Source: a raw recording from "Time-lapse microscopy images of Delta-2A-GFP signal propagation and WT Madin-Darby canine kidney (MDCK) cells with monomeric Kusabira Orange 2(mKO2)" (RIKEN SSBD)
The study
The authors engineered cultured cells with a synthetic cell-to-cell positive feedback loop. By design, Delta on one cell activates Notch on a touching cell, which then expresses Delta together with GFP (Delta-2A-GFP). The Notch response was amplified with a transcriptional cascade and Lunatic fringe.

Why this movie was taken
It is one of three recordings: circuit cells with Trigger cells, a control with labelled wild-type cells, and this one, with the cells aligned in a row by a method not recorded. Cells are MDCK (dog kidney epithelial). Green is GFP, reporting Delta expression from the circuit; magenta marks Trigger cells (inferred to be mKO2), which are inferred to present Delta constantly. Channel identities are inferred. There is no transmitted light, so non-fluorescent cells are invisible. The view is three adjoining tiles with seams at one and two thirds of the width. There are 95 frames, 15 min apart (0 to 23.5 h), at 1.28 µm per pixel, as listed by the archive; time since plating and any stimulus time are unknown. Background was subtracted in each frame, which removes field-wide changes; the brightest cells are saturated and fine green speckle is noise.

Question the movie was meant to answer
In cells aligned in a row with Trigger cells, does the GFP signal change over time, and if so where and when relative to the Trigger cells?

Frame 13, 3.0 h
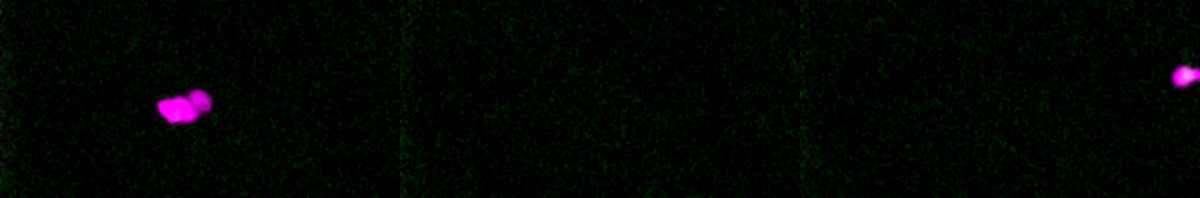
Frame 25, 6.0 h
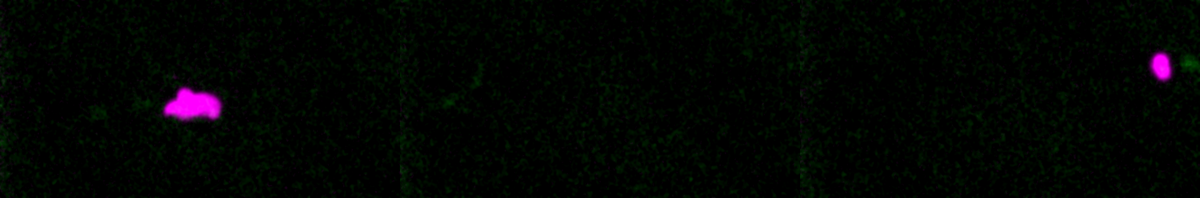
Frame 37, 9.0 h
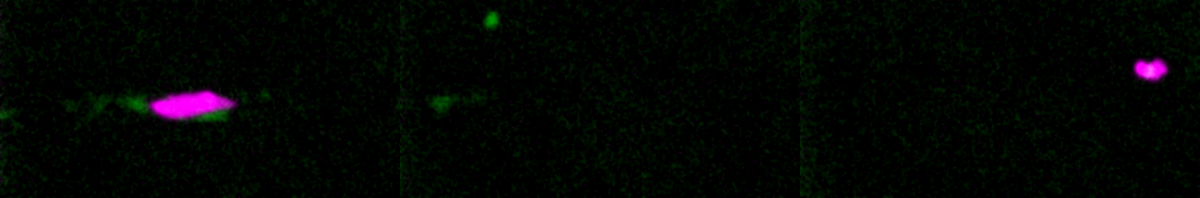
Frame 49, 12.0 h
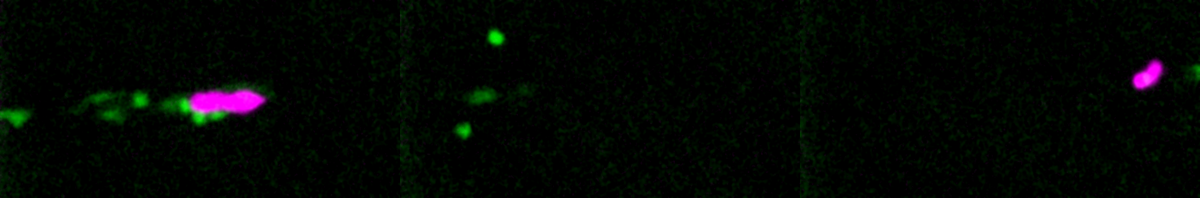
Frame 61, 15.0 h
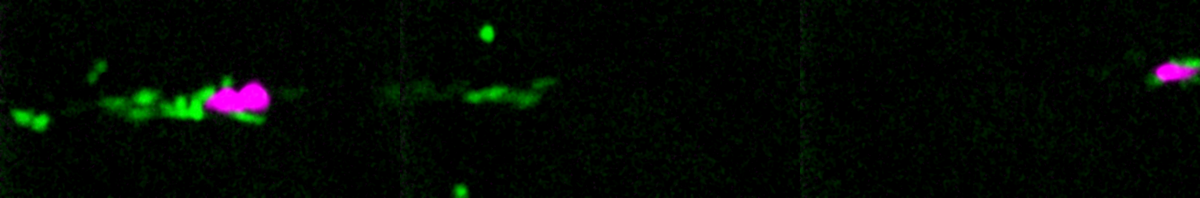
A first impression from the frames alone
Two neighbouring responders switch on together with no visible Trigger, about as early as cells touching Triggers. Frames: two faint GFP-positive bodies, close to each other and similarly dim, are traceable at 6.0 h. GFP at the joined Triggers' outer tip appears only from about 7 h. The joined Triggers never reach this place during the recording. Known: positive-feedback circuits can fire spontaneously when basal expression crosses a threshold. Inference: a leaky Delta cell may have nucleated the loop, or an early contact may be remembered. The matched timing and dimness also suggest sisters that inherited one activated or leaky state from a mother that divided before GFP was visible. This would make the row a self-igniting medium rather than one driven only by Triggers.

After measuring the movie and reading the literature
Engineered cells switch on far from visible Triggers
In one film of a row of cells built to switch each other on by touch, two neighbouring cells lit up about 0.26 mm from the nearest visible starter cell, at about the same time as cells near the starters, and green later appeared on both sides of them; whether they lit by themselves or had met a starter before filming cannot be told.

The tests that would settle this cannot be run: there is no Trigger-free row, no Notch inhibitor, no film from plating and no transmitted light, and no other movie could be opened. What follows is one event, plus a weaker second, in one film.

The circuit in these MDCK cells is meant to pass a Delta signal from Trigger cells to responders, each lit responder lighting the next. If visible Triggers were the only source, GFP should start beside them and move outward. It does not do only that. Of five bodies or sites detectable by about 6 h, two form a pair 259 µm from the nearest visible Trigger edge. They are visible in single frames, the noise is steady, and red light there is no higher than in control regions.

Two points in the first reading change. GFP at the Triggers' outer tip is detectable by 5.75 h, not 7 h, so the pair is synchronous with it to within about an hour at every threshold tried. And the dark stretch is narrower than it looks: from about 6.5 h a weak dot lies beside the Trigger and weak signal lies left of the pair, against a seam. Only about 100 px between them stay below detection up to 12.75 h.

The later course makes the pair look like a source. The upper body rounds and leaves at 8 h while the lower stays. Green then appears on both sides, and the corridor closes in its middle at about 18.75 h. The right front advances at 15-16 µm/h at three thresholds; the inner fronts' speeds are threshold-dependent and not used. That contact induction carries the spread is inferred, since unlit cells are invisible. A second dim pair lights at 21.25 h, over 300 px from any visible Trigger but only about 130 µm from the advancing green front, and across a seam. It supports ignition weakly.

Leak or chance ignition explains both foci and is known in a synNotch relay that nucleates without a trigger (PMC13232235). The matched onset speaks against it and for a Trigger contact before filming, which the circuit then carried forward. The two may both be true, one per focus. A thin process or an out-of-field Trigger is not excluded. Matched brightness fits sisters or mere neighbours; no division is seen.

I put Trigger-independent ignition a little under one half. The source paper could not be read; the record does not mention this. Trigger-free rows with and without a gamma-secretase inhibitor, filmed from plating with a nuclear label, would decide. The safe lesson is that this film does not show a single wave from the visible Triggers.

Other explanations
1. Trigger contact before frame 1, or a Trigger since lost (about 33%). FOR: matched onset and similar growth at isolated and Trigger-tip sites fit a shared start at plating or mixing; rounded cells in this film leave the row and travel. AGAINST: no Trigger at the site in the first 5.5 h; does not easily explain the focus at 21.25 h, although that one could be seeded from the green front 130 µm away.
2. Thin process, Delta-bearing debris, or a Trigger out of field or poorly labelled (about 14%). FOR: field only about 250 µm high; thin processes would be invisible; a red speck is shed near the Triggers at 6-7 h; a weak green dot at x 244-267 and signal at x 388-412 narrow the dark corridor to about 100 px. AGAINST: no red at the site.
3. Leaky or non-circuit GFP cells, or dying cells, with coincidental later spread (about 8%). FOR: the upper body rounds and leaves. AGAINST: undetected for at least 4.5 h, then a sustained rise; lower body persists.
Sisters: matched intensity (within about 10-45%) fits sisters or merely two neighbours; no division is visible. Cannot tell.
Processing: see tried and rejected.

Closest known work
PMC13232235 (JAPI preprint, bioRxiv 2026; passages opened) is the nearest. Same: an engineered contact-dependent self-activating relay that nucleates locally without external trigger and spreads as GFP waves. Differs: L929 fibroblasts, synNotch with GFP ligand, 2D, demonstrated without Trigger cells. Left as new here: at most a possible example in a Delta-Notch MDCK row with Triggers present, and the matched timing with Trigger-tip cells.
PMC7613405 (review; passages opened): general statement that lateral patterning arises from small stochastic events; no such experiment in the passages read.
PMC5134009 (abstract opening only): protrusion-mediated signalling, relevant to rival 2.

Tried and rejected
Could processing make it? Gain step: blank-strip noise and mean flat. Averaging: the pair is visible in single raw exported frames, so stacking did not create it. Seam: focus 1 is 20-75 px off the seam; focus 2 straddles one, so it is weaker, though its left body is off it and off-row seam boxes show no sustained rise. Per-tile background subtraction, smoothing and 8-bit clipping can hide dim GFP, so 'dark' means below detection and onset times are detection times. Projection is unknown (no record of z handling).
Hidden dim Trigger: no red above controls. Isolated site earlier than Trigger tip: rejected as a finding, differences are 0.25-1.25 h and threshold-dependent. Complete faint chain across the corridor: not found at x 280-380, but its ends carry weak signal. Inner-front speeds: rejected, threshold-dependent. Sisters: undecidable. Literature: ten searches, one close match.

